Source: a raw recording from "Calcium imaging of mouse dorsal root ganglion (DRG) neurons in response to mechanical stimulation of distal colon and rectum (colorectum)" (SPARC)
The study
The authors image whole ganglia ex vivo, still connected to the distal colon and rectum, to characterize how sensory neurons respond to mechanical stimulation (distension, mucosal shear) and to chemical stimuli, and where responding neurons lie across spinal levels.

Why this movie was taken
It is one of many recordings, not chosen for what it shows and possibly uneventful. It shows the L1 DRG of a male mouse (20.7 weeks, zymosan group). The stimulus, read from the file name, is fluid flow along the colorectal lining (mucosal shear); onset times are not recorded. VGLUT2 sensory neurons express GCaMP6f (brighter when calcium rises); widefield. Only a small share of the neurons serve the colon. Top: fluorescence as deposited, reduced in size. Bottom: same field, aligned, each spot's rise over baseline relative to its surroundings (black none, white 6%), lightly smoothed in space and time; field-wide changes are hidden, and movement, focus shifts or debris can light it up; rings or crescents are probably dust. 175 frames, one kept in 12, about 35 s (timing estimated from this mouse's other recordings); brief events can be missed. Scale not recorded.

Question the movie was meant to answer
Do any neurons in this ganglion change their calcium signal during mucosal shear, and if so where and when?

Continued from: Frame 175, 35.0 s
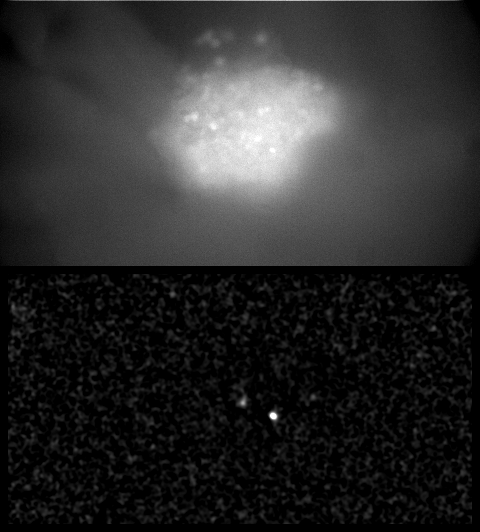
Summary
Sensory neurons in this L1 ganglion send axons to the periphery. Spikes that invade the soma open voltage-gated calcium channels, so GCaMP6f brightens; pumps and buffers then lower calcium.

Most neurons stayed near baseline while several changed at staggered times. One cell brightened briefly in the first two seconds, with a weaker neuron at the rim. An edge neuron, perhaps briefly active near 3.8 s, rose at 9.5 s and stayed raised until about 15 s. A second neuron fired at about 14 s and again at about 19 s. A third rose from 16.3 s, sat at the display ceiling at about 18 to 21 s and refired near 28.4 s. The fourth signal, at 19.3 s, was the first cell firing again, about twice as strongly as before.

A fifth neuron was weakly raised from about 24 s. The rim neuron rose again from about 26 s to 31 s, and a probable responder on the smear's border was active near 28 to 33 s. A deep neuron next to the fifth rose steeply from 29.8 s and stayed at or near the ceiling from 30.6 s to the end. Broad smears and paired dark and bright patches (6 to 12 s and later) were probably tissue movement or focus; a similar smear recurs in the same place in another recording of this ganglion.

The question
Partly. Individual neurons do change their calcium signal. The best evidence is the first neuron (0.2 to 2.6 s and 19.3 to about 26 s), the edge neuron (9.5 to about 15 s), the second (13.9 to 16.7 s and 18.9 to 20.9 s), the third (16.3 to about 25 s) and the deep neuron (29.8 to 35.0 s). The raw fluorescence rises in all five. Most lie between the ganglion's centre and the side bearing the edge neuron and loose cells. The rim, border and fifth neurons are probable; the late spot beside the deep cell (35.0 s) is less certain.

The movie cannot show that shear caused any of this: flow onset is unknown, the neurons were not identified as colonic, and no known flow-free period allows comparison. The first, second and rim neurons also fire in another shear recording of this ganglion and, with the edge neuron, in one probably made during distension. Their activity is therefore not specific to shear. They may be afferents sensitive to both stimuli, a class described in lumbosacral ganglia (PMC6513768), or spontaneously active.

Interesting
1. Neighbouring neurons fired in overlapping but staggered periods (13.9 to 20.9 s). This could mean nearby receptive fields, or coupling through satellite glia, which increases after colitis (PMC4602093). Confidence is low, since focus may favour that region. Retrograde tracing from the colon, a gap-junction blocker and volumetric imaging would separate these.

2. Discharge patterns differed: repeated volleys (third), moderate sustained elevation (edge) and a plateau at the ceiling (deep neuron). One cell also varied with itself: the first cleared its opening burst with a time constant near 1 s, but took over three seconds to lose half of its larger second load. Slow mitochondrial release or tapering spikes could explain that. I am fairly sure the patterns differ, unsure why. Repeated timed flow steps, colonic nerve block and vehicle-treated mice would test this.

3. The fifth and deep neurons lie about one soma apart, and both signals show at 29.0 to 29.4 s before one fades and the other climbs. Other active cells kept their positions, so these are probably two adjacent cells firing in succession rather than one cell displaced. Whether they share an input is open; full-rate traces with local motion correction could decide.

